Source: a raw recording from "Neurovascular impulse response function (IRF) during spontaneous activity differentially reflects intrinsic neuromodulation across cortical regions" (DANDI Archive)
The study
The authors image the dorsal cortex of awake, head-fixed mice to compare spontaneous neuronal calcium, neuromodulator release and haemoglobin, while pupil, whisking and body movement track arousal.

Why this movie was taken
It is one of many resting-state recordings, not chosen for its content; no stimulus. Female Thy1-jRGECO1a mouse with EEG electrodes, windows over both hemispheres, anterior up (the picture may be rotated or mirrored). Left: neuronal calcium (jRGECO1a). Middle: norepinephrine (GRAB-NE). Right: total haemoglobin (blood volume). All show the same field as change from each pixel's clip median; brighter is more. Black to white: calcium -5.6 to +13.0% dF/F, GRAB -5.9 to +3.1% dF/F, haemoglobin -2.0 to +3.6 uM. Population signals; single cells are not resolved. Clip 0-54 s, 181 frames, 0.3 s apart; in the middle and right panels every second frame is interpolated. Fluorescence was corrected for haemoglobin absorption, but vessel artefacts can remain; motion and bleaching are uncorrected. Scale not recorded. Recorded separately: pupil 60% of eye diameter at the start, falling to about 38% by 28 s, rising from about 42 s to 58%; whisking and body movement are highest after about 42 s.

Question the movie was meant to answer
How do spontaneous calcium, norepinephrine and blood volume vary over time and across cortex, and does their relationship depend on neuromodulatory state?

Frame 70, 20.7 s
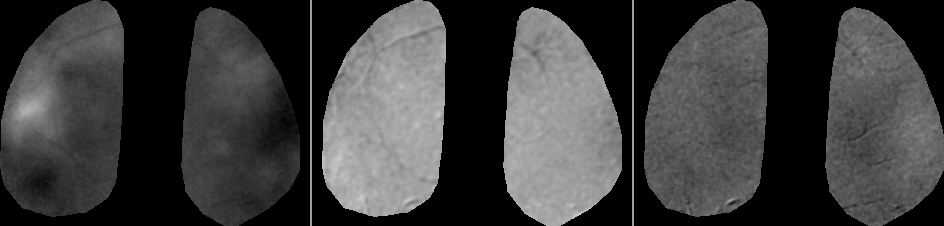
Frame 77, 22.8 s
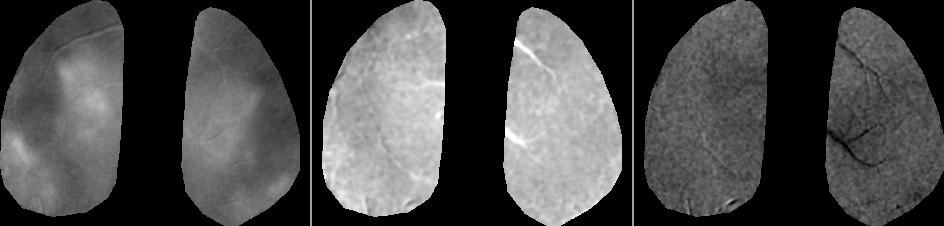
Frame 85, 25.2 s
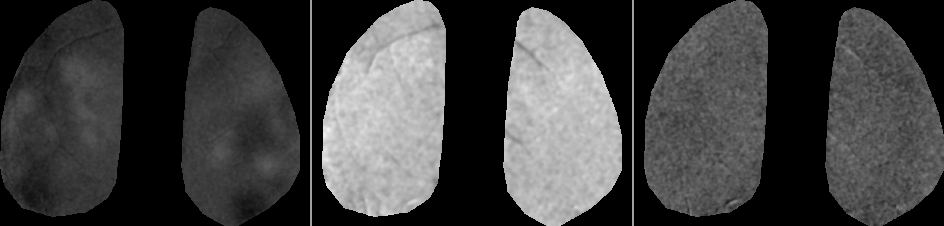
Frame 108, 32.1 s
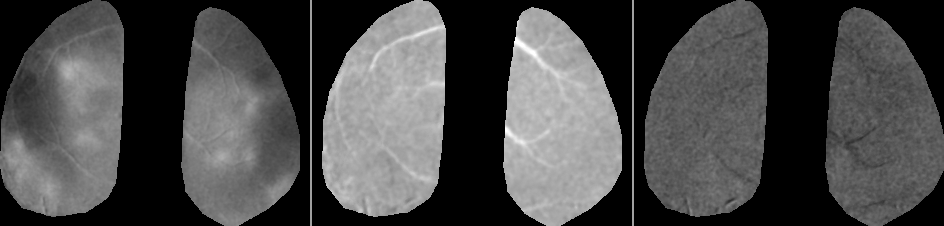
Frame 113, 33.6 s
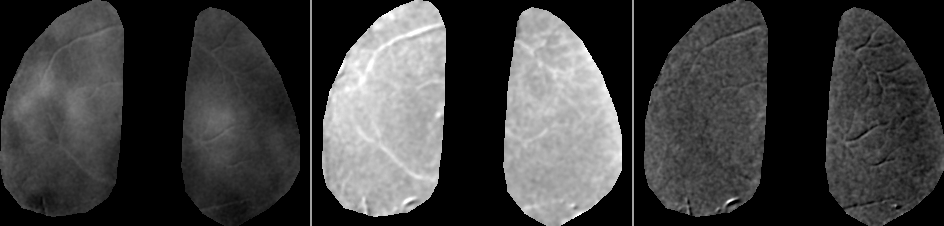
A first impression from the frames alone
Local GRAB-NE dips follow calcium patches by about 1-1.5 s during the small-pupil period, possibly a hidden blood response. Seen: lateral calcium fires at 16.8 s and anterolateral GRAB-NE is relatively dark at 18.3 s. Lateral firing at 20.7 s is followed by a lateral dip at 21.6 s, and anterolateral firing at 39.9 s by a darker anterolateral zone at 41.4 s. The 30.6 s dip follows the anterolateral flare noted at 29.7 s. After the 22.8-23.7 s medial burst, a segment of the medial tree that darkens strongly at 44.4 s is already faintly dark at 24.6 s. Haemoglobin in this hemisphere shows little at these moments. Inference: residual absorption would make GRAB-NE an accidental, sensitive readout of local neurovascular responses, so coupling at low arousal may be underestimated in the haemoglobin panel. A real local fall in norepinephrine is the alternative. The 36.9 s lateral surge has no obvious dip at 38.4 s, so the relation is not reliable frame by frame.

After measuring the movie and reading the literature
Local norepinephrine-sensor dips after activity, probably partly blood artefact
Where a patch of mouse cortex becomes active, the norepinephrine-sensor picture turns darker than the rest of that hemisphere about a second later, in step with a local rise in blood volume; imperfect correction for blood absorption probably accounts for about half or more of it, and the rest is unexplained.

The deciding experiment cannot be run here: the mutant-sensor movie has no calcium channel, and raw 470 nm and reflectance signals are not supplied. Some tests that could be run went against a pure blood account, so I claim less than at first.

What is seen. In the small-pupil period the sensor panel turns darker, relative to its hemisphere, where calcium fired 0.9-1.5 s before. This holds in both hemispheres, in about nine of ten original frames, falls off within about 40 pixels, and exceeds time-shift and block-permutation nulls. It depends on removing the hemisphere mean; without that, r is only -0.05. Blood volume rises at the same place and delay, so the reader's impression that haemoglobin shows little is wrong. The lobe is clear in 3 of 5 movies with calcium, from 2 of 4 mice, both with bilateral windows; it is weak in a third mouse and reversed in a fourth.

What causes it. A failure of blood correction predicts that the sensor response follows how well each region is corrected. Over 24 regions from 8 hemispheres, slope times blood response predicts the sensor response at r = 0.86, and no single mouse drives this (0.76-0.90 when one is left out). Overcorrected cortex in one mouse gives a rise instead. A sensor blind to norepinephrine has residual slopes of both signs, and during arousal the sensor falls as blood volume rises, opposite to expected norepinephrine release.

Against it: much of that correlation lies between hemispheres. Within them the order is right in 5 of 8, with a gain of 0.40, and fails in this movie's left hemisphere. At gain one, blood predicts 40-60% of the dip in bilateral mice, leaving a negative remainder in 6 of 6 hemispheres, though a mouse-level bootstrap of the intercept includes zero. Removing haemoglobin leaves r near -0.3, and more spatial averaging does not reduce it. Underestimated slopes, unseen oxygenation changes or a real norepinephrine fall could fill the gap; none is tested.

Could processing make it? Interpolated frames were excluded. Pixel-median subtraction cannot make a lag. Removing the hemisphere mean makes the dip visible and creates opposite values far away, but identical processing gives no dip or a rise in two mice. The 54 s excerpts limit precision, and correction by the authors is the suspected source. A zero-lag positive peak fits known dye crosstalk and contributes little.

The nearest paper opened, PMC12119086, already shows blood mimicking GRAB-NE in widefield. Only the calcium-triggered form is left as new. The source paper was not accessible. I judge this probably an artefact of a known kind, with an unexplained part.

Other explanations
Real local NE fall, or another tissue-origin loss of fluorescence, adding to the artefact: not excluded. Observed minus predicted is -0.043 to -0.088 (% NE per % calcium) in 6 of 6 bilateral hemispheres, but +0.029 and -0.004 in the 2 single-window ones. The intercept is -0.030, with a hemisphere bootstrap of -0.077 to -0.012 but a mouse bootstrap of -0.072 to +0.014, which includes zero. About 20%.
Analysis: removing the hemisphere mean creates opposite-sign values far from a patch and is needed to see the dip; it does not explain why the dip is lagged, local and absent or reversed in 2 mice analysed identically. About 5%.
Motion: fine-scale NE-HbT r is positive (0.28/0.30), the wrong sign and scale; under 3%.
Crosstalk: zero-lag positive NE peak (0.13-0.36 depending on the subset) fits jRGECO1a emission under 470 nm, 3-9% in a rig of this design. With calcium autocorrelation -0.13 to -0.21 at 0.9-1.5 s it adds about -0.045% of -0.33% (inference); lags 0-1.8 s were fitted jointly in a check and the lobe stays.
Chance: excluded by two nulls.

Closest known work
Nearest: PMC12119086 (opened by passages). GFP shows haemodynamic occlusion, heterogeneous over dorsal cortex; widefield GRAB-NE1m responses resemble GFP responses. Same: blood mimics NE signals. Differs: aligned to locomotion, gratings and mismatch; the passages read show no calcium-triggered spontaneous dips and no local check of a reflectance correction. Left as new: only that particular form, at about 1 s lag, after such a correction.
PMC11177117 (opened by passages): similar calcium/GRAB-ACh/haemoglobin system; correction uses estimated pathlengths; 3-9% jRGECO1a crosstalk, left uncorrected. Passages read report no residual local dips.
PMC10661869: tried, not available.

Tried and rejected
Frame 62 (18.3 s) as data: interpolated. Haemoglobin silent: rejected. 38.4 s as a clear exception: weak dip, r -0.55. Noise in HbT as full reason for the surviving partial correlation: heavier smoothing leaves it unchanged. Blood residue as the whole dip: 40-60% at gain 1 in bilateral mice. Fine-scale NE-HbT anti-correlation: it is positive. Slopes including the hemisphere mean: replaced, they mix in arousal. Without mean removal the dip nearly vanishes and the partial correlation given HbT is slightly positive, 0.05-0.14.

